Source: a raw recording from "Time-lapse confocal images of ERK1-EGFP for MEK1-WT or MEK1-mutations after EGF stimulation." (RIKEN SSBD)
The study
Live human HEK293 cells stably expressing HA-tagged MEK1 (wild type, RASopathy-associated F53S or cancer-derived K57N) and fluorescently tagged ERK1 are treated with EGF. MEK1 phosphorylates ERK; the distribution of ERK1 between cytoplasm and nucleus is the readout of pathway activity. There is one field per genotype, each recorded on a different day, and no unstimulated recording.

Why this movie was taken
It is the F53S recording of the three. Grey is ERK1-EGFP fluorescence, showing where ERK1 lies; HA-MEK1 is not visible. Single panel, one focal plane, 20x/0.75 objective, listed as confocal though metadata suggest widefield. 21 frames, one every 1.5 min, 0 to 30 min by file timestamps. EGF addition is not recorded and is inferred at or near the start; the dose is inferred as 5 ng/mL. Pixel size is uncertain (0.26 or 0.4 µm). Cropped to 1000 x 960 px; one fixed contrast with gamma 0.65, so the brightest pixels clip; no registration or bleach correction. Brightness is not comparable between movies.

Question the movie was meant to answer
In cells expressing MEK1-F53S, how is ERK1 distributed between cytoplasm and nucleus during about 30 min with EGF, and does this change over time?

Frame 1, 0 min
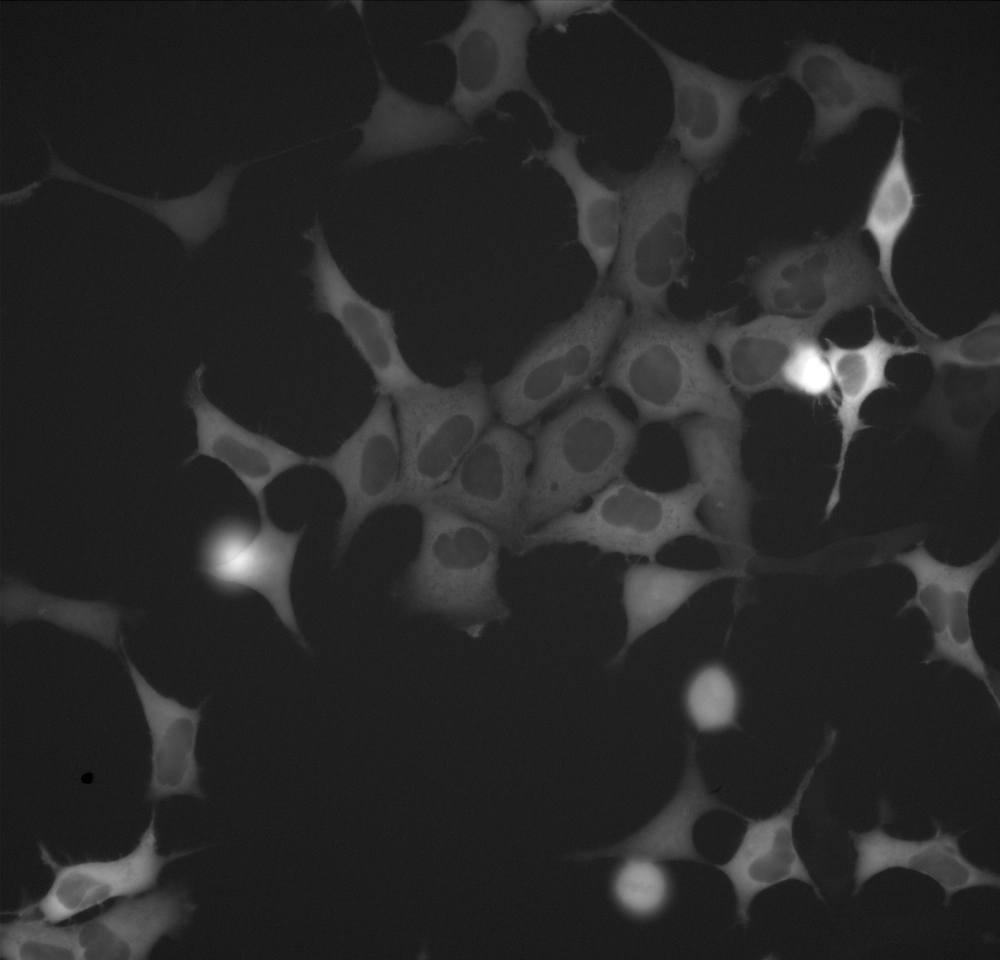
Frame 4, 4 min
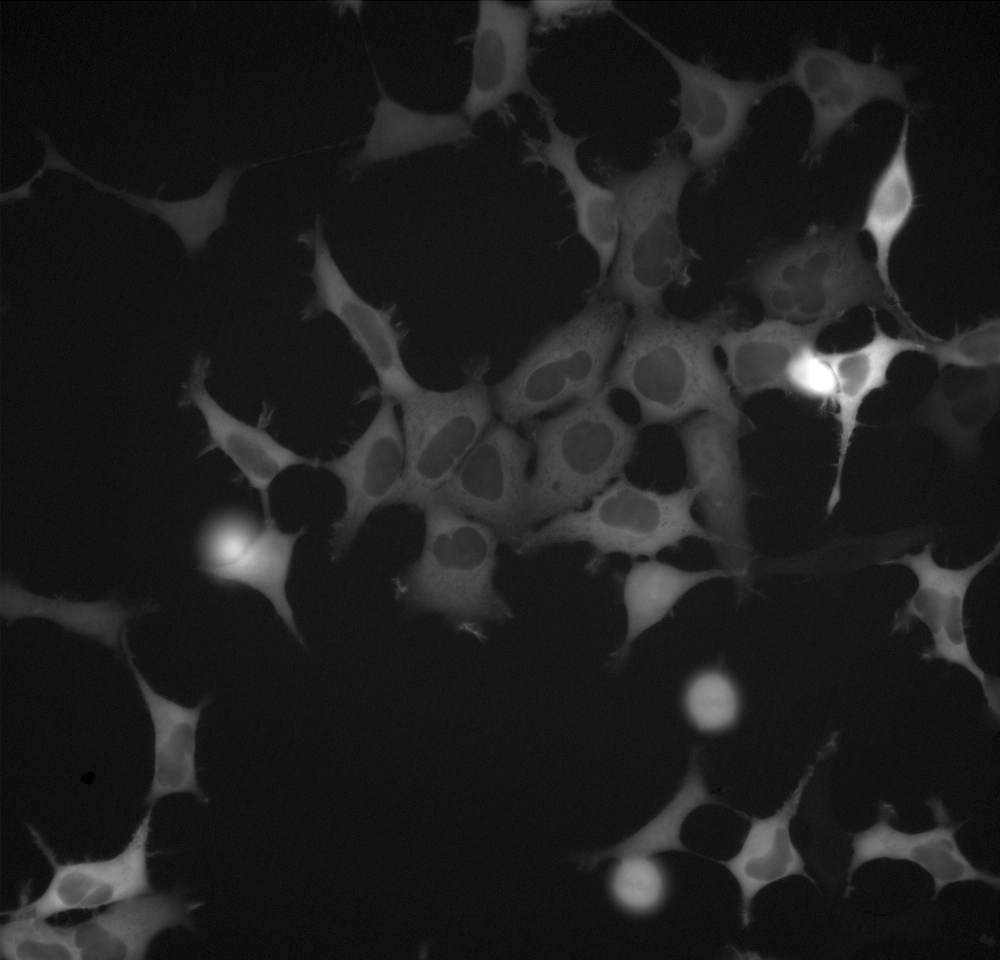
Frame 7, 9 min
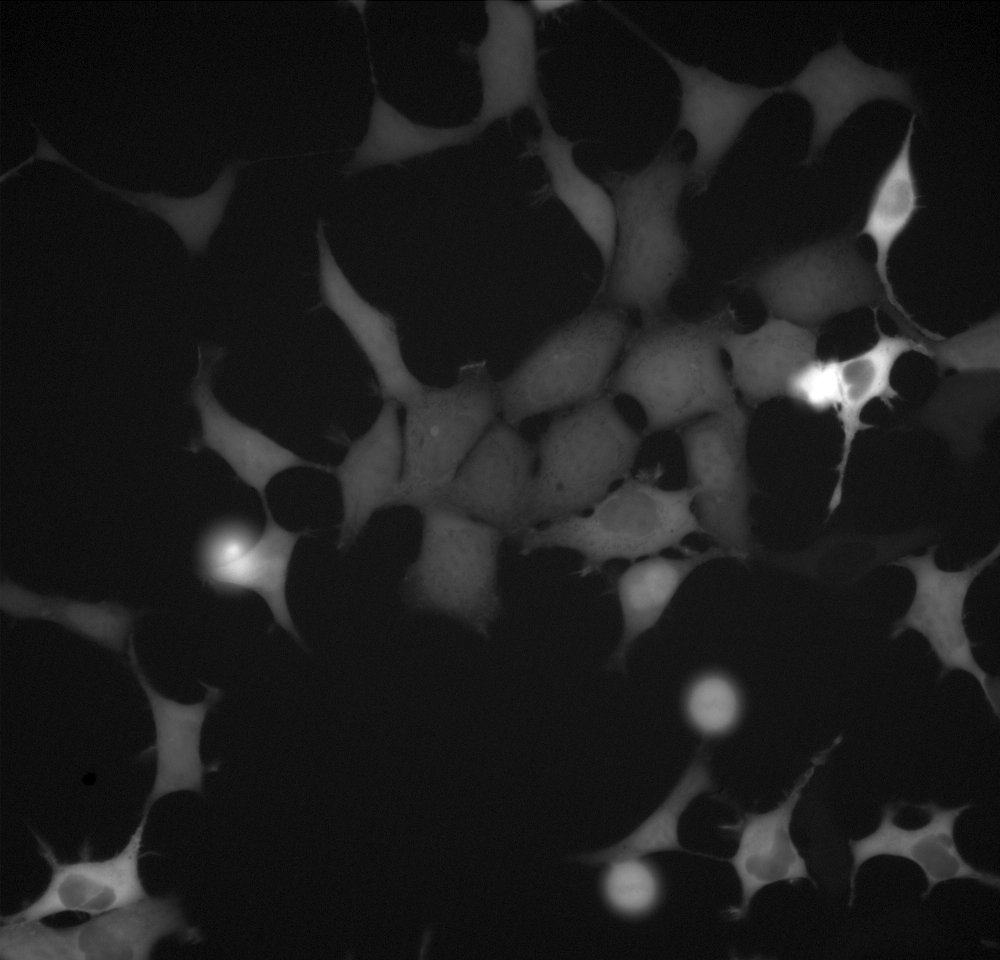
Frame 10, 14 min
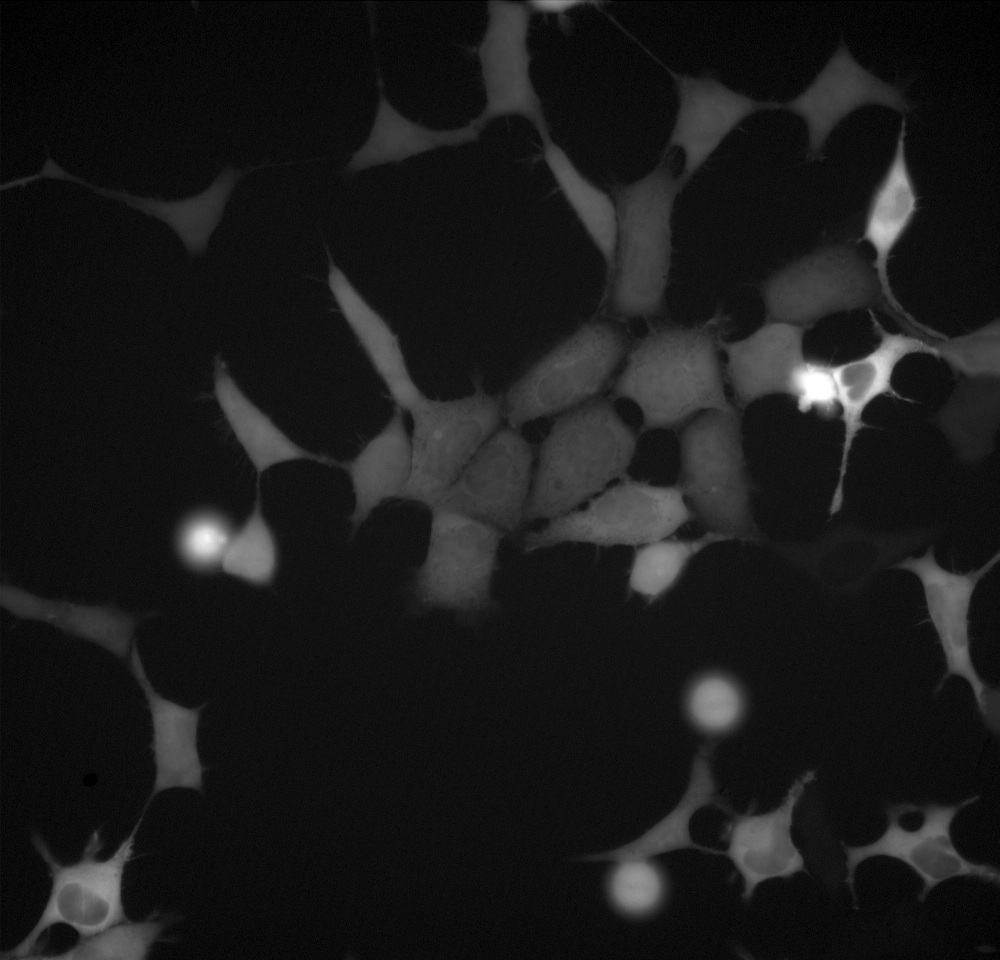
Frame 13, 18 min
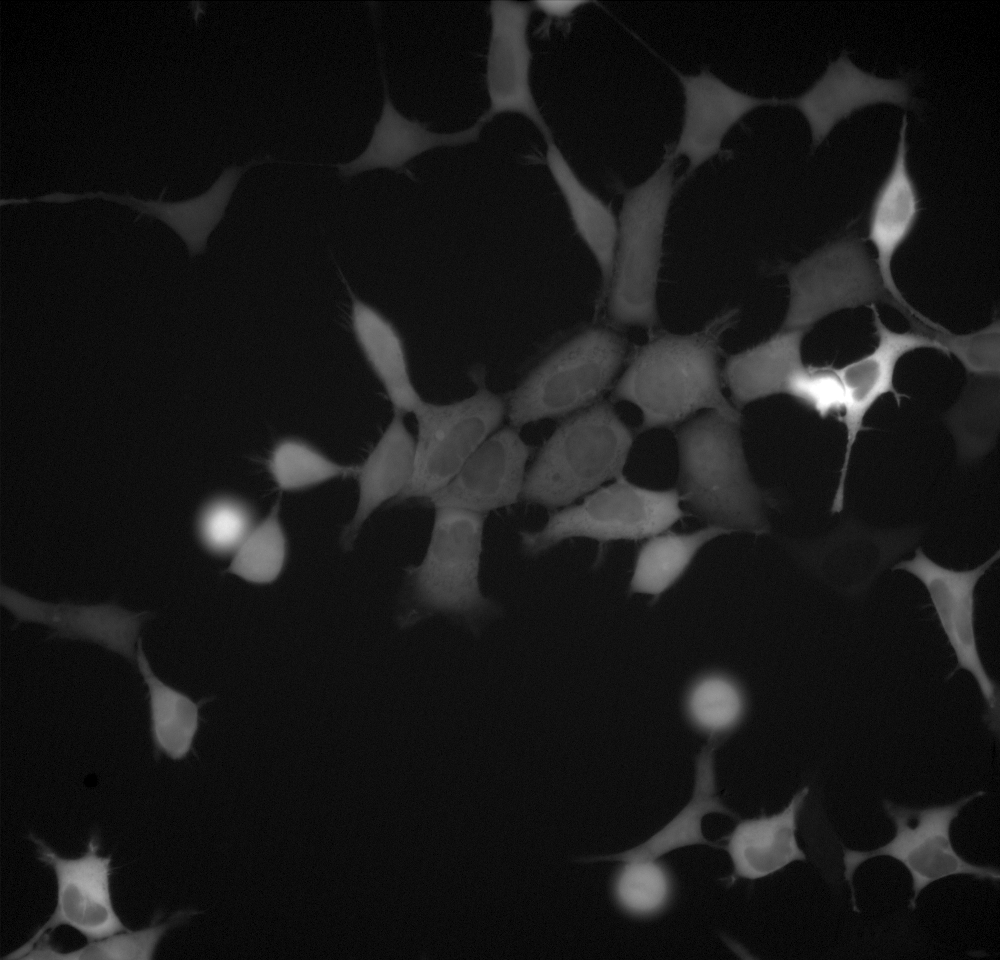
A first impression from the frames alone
Bright ERK1 cells largely keep ERK1 out of the nucleus through the whole pulse. Seen: these cells keep dark nuclei while most neighbours fill, and the bright lower-edge cluster cell fills only at about 10-12 min. Inference: excess ERK1 may outrun active MEK1, so only a small fraction is released. Alternatively, these cells may carry more MEK1 anchor, fewer receptors, or less MEK1-F53S. If dose-dependent, the reporter itself alters the response and population averages would mislead.

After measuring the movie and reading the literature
Brightest ERK1 cells respond weakly, late or never
In one recording of cells carrying a mutant MEK1, six of the seven brightest cells moved the tagged signalling protein ERK1 into the nucleus late and only in part, or not at all, but only three stayed unresponsive throughout, and the cause was not tested.

What cannot be tested comes first: MEK1, phospho-ERK, cell thickness and unstimulated cells were not recorded, so the cause stays open.

MEK1 both activates ERK and holds it in the cytoplasm. The first reader saw bright cells with dark nuclei and proposed that excess ERK1 outruns active MEK1.

Of 27 nuclei, 3 stay flat (A, B, D), 4 respond late or weakly (C, E, F and dim Z), and 20 reach a nuclear/cytoplasmic ratio of at least 0.85. Dark nuclei of A and D are sharp in every panel, and moving the sampling points leaves them flat. B is thick and its ratio is weak evidence. E, named with the bright lower cells, actually dips and then rises to 0.74 at about 10.5 min. F peaks near 12 min, as the reader said. So "through the whole pulse" is true of 3 cells, 2 of them securely.

The link with brightness is real in this field, but not clean. Six of the seven brightest cell bodies are weak or late, against one of the other twenty; the cut-off was chosen afterwards. G2 is bright and fills fully; Z is the dimmest and is weak. Rank correlation with peak ratio is -0.48 (p 0.011), but loses significance without A and B (p 0.067), and a second ring definition weakens it (p 0.068) and abolishes it for gain (p 0.46). Delay does not correlate significantly (p 0.12). This is one plane with no projection or frame averaging, but widefield light sums over depth, so thick compact cells look bright; that could create part of the association. It would not keep A or D dark.

Wild type offers one similar edge cell for frames 1-9 and otherwise no trend (17 nuclei, p 0.61).

For A and D, limited MEK1 fits poorly: nuclear gains of 11.5 and 3.2 units compare with 36-103 in 18 of 20 full responders, and excess ERK should leak into resting nuclei (PMC4627772), whereas A starts excluded. Strong anchoring or little signal is likelier, by inference. Against this, B and C gain as much as ordinary cells, and dim Y only 14.4. For C, E and F excess ERK remains plausible, since higher ERK2 is known to slow phosphorylation (PMC3774369). There, high expressers lead by 12-15 min; A and D do not respond by 30.

The likely source paper plots averages; passages read do not mention this. The slow part is known; the flat cells are few. High phospho-ERK with a dark nucleus would mean anchoring; low would mean no signal.

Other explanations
1. First reader's: excess ERK1 outruns active MEK1. About 30%; most plausible for late, partial C, E, F. FOR: 6 of the 7 brightest are weak or late; B and C gains fit a fixed release; higher ERK2 level is known to slow phosphorylation (PMC3774369). AGAINST: A and D gain too little in absolute terms, and A starts excluded.
2. Cells receiving little signal, or stressed (A touches bright debris). About 15%. FOR: A and D flat; Z weak though dim. AGAINST: A and D keep changing shape and extending processes (by eye).
3. Optical: widefield thickness and blur. About 10%. It could produce much of B and part of the brightness association, because compact thick cells look bright. AGAINST: blur fills a dark nucleus rather than keeping it dark, so it does not explain A and D.
4. Less MEK1-F53S in these cells: untestable; would not by itself explain A's strong resting exclusion.

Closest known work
Nearest: PMC3774369 (opened, passages). HeLa and MCF7 cells binned by ERK2-GFP: at 5 min after EGF phospho-ERK peaks at submaximal ERK, and half-rise lengthens from 1.68 to 6.24 min with ERK level. Same: more ERK, slower response. Differs: ERK2 phosphorylation in fixed cells with endogenous ERK knocked down; high expressers lead by 12-15 min. Left as new: only the flat cells A and D in F53S (B uncertain), with cause unknown.
PMC4627772 (opened, passages): excess GFP-ERK2 fills resting nuclei, MEK1 co-expression restores exclusion; opposite direction to bright excluders.
PMC9279491 (opened, passages): same system, likely this movie; averages only in the passages read.
PMC2585810 (opened, passages): ERK-GFP shuttling; no expression dependence in passages read.
PMC5130170 (abstract opening only): modelled protein-level variation in EGF signalling.
PMC9860118 (abstract opening only): ERK stays cytoplasmic after stimulation in mouse stem cells.

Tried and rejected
Fixed-amount release: disfavoured for A and D, not for B, C, E (25.2) or F (73.8). Calling D ordinary in brightness: rejected, its body ranks 6th of 27 although its ring ranks lower. Calling E an excluder: rejected by its trace. Second ring definition gave G2 only 0.52 to 0.59; rerun with hand points and jitter gives 0.43 to 1.06, so that was mask slippage. The same run raised starting D to 0.78 and Z to 0.87, both then falling to 0.73, so absolute ratios depend on the ring. WT first attempt crashed; WT edge cell discarded after frame 9. K57N points discarded. Flow masks slip late for X (unreliable after about frame 13). H and I peaks (21 min) are affected by rounding.

